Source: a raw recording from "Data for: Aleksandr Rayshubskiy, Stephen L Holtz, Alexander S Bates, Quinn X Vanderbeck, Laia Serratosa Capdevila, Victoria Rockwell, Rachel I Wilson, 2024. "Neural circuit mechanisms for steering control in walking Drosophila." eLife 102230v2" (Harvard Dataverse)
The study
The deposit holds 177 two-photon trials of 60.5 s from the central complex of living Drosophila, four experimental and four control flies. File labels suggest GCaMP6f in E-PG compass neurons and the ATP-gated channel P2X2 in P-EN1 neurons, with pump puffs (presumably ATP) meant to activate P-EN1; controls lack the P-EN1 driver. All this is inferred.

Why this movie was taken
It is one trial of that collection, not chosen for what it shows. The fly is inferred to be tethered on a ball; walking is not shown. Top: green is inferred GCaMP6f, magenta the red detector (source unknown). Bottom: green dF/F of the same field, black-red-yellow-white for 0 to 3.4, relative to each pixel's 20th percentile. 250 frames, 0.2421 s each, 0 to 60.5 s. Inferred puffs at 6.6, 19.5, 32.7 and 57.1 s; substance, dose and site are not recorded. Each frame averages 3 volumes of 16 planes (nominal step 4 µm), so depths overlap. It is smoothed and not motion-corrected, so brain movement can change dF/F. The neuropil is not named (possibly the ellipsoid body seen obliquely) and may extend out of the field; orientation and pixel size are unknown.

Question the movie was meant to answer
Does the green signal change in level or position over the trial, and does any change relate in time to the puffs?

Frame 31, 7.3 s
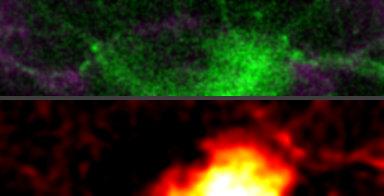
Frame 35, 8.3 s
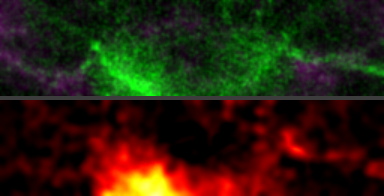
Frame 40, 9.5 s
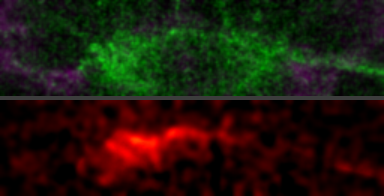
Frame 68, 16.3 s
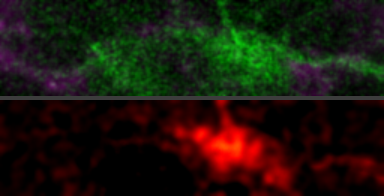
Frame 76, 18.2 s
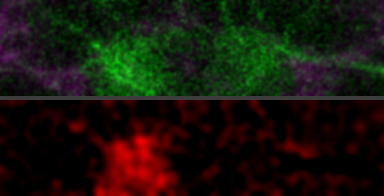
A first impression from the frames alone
Puffs recruit the lower arc, a sector that is rarely a strong site without a puff. Seen: after each puff the strongest calcium lies at or reaches the lower margin (7.3, 20.7, 34.3, 57.6 to 58.6 s), whatever came before: near silence, weak scattered activity, an upper first-flank focus or weak crest activity. After the third puff an existing upper-flank focus expands down to this margin. Strong unprompted foci instead sit in the flank bodies (32.3, 38.9, 43.5, 51.8, 55.2 s) or weakly at the crest. The shared feature may therefore be the recruited sector, which covers the fourth puff too, rather than the first-flank-to-second-flank sequence. Inference: P-EN1 drive, or ATP access, could be uneven around the ring and bias the bump to one place. Four puffs are few, and the lowest rim is cropped.

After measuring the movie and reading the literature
Each puff sends compass activity to one place
In 16 of 16 usable puffs from three experimental flies, activity in the fly's compass ring rose in the same lower sector, and the study's own Methods already say that the activity tended to jump to the same place in every trial of a given experiment.

What could not be tested comes first: no trial with a moved pipette, vehicle, visible bolus or walking was available, so the cause is inferred from the paper.

The fly's E-PG compass neurons carry one patch of activity on a ring, the bump, marking heading. P-EN1 neurons push it round when the fly turns. Presumed ATP puffs excite P-EN1 here, and the first reader noticed the calcium focus then appearing low on the ring.

That is real. After 4 of 4 puffs the focus starts or peaks at the lower margin, in sectors 56, 56, 56 and 101 degrees, from pre-puff angles of 147, -172, -18 and -128. All four rises exceed every comparable quiet moment without a puff. Raw green gives the same sectors, and movement is 1 to 2 pixels on a ring 200 wide. Angle clustering in this trial alone is not significant (p = 0.16), puff 4 lands further round, and after puffs 1 and 3 the focus slides through the bottom arc, so some of the lower-arc signal is transit.

It repeats in three more movies: over three experimental flies, the sector rose in 16 of 16 usable puffs, above the 95th percentile of matched moments in 16 and above all of them in 14. The brightest sector was 56 degrees in 13 of 16. Landings cluster more tightly (R 0.93) than displacements (0.51), favouring a fixed destination over a fixed rotation, although fly 19 alone cannot tell them apart.

Part of the claim narrows. 'Rarely strong without a puff' is true of this trial (0 of 44 bright frames) but not generally: 9/38 in fly 19, 19/43 in fly 22, 43/51 in control fly 01. In that control the post-puff peak is low in 8 of 8 puffs, yet no puff exceeds all matched moments (0/8). Puff-locking, not position, is the signature. Control fly 03 shows no detectable bump, so one control movie carries this. Depth averaging, low baseline and cropping could inflate the lower sector or bias its angle, but not lock it to puffs.

The paper explains it. The pipette sat in the protocerebral bridge, generally near glomerulus 4, and 'the bump tended to jump to the same location in every trial', which the authors used to time puffs for large jumps. Local P-EN1 drive set by pipette site is the likely cause. Only the similar sector across three flies went unmentioned in the passages read, and a shared target predicts it. Genuine, reproducible, already reported.

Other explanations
1. Fixed rotation. Against: main movie displacements -100, -157, 59, -134 and fly 22 -104, 81, -170, 151, -122 differ widely while landings agree (R 0.90 and 0.98). For, or undecided: fly 19 cannot separate the two (landing R 0.92, displacement R 0.83), since most starts were alike. About 4%.
2. Sector gain or projection: low baseline and oblique averaging over depth favour the lower sector. For: control fly 01's bump peaks there with and without puffs. Against: raw green and per-sector scaling keep the effect, and the same projection gives no puff-locked rise in that control. It may inflate size and shift the apparent angle; about 3% as sole cause.
3. Operator timing: the authors timed puffs by hand for large jumps, so puffs avoid moments with the bump already there. Tested by matching on pre-puff state: 16/16 exceed the 95th percentile. It exaggerates contrast but does not explain the landing. About 1%.
4. Movement or light artefact. Against: shifts of 1 to 2 px, flat red background. Under 2%; tested in the main movie only.
5. ATP acting without P-EN1 P2X2. Against: 0/8 in control fly 01 above all matched moments, plus the paper's own controls. Only one informative control movie. About 3%.

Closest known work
PMC12279373 (opened) is the nearest: same data and same effect, stated in words. Left over: the counts, the state-matched test, and the similar image sector in three flies; these are detail, not a new phenomenon. Green et al. 2019, cited there for the method and earlier bump jumps: tried from memory as PMC7688015, not in the open collection, unread. PMC6320684, tried from memory as an earlier Green et al. paper: also unavailable, unread. PMC5440168 (not opened; search abstract only): how P-EN cells shift the bump during turns; no ATP landing site in the abstract. PMC10881397 (not opened; search abstract only): chemogenetic stimulation of cells downstream of the compass; a different question.

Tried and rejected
Landing clustering in the main trial alone: p = 0.16. The same test gave p = 0.008 in control fly 03 (dF/F; 0.0485 after scaling), a noise-dominated movie with no sector rise (p = 0.77), so it is not a reliable marker. Shifted-time nulls ignore hand-timed puffs and were replaced by the state-matched test. Phase-correlation registration failed its injected-shift check and was replaced. Position alone as a marker was rejected because control fly 01 passes it (8/8 by brightest sector). A check stopped on an end-of-file puff and was rerun as a check. Not run: moved pipette, vehicle, no-puff fly 19 trials 11 and 32 (five-movie limit), movement checks outside the main movie.

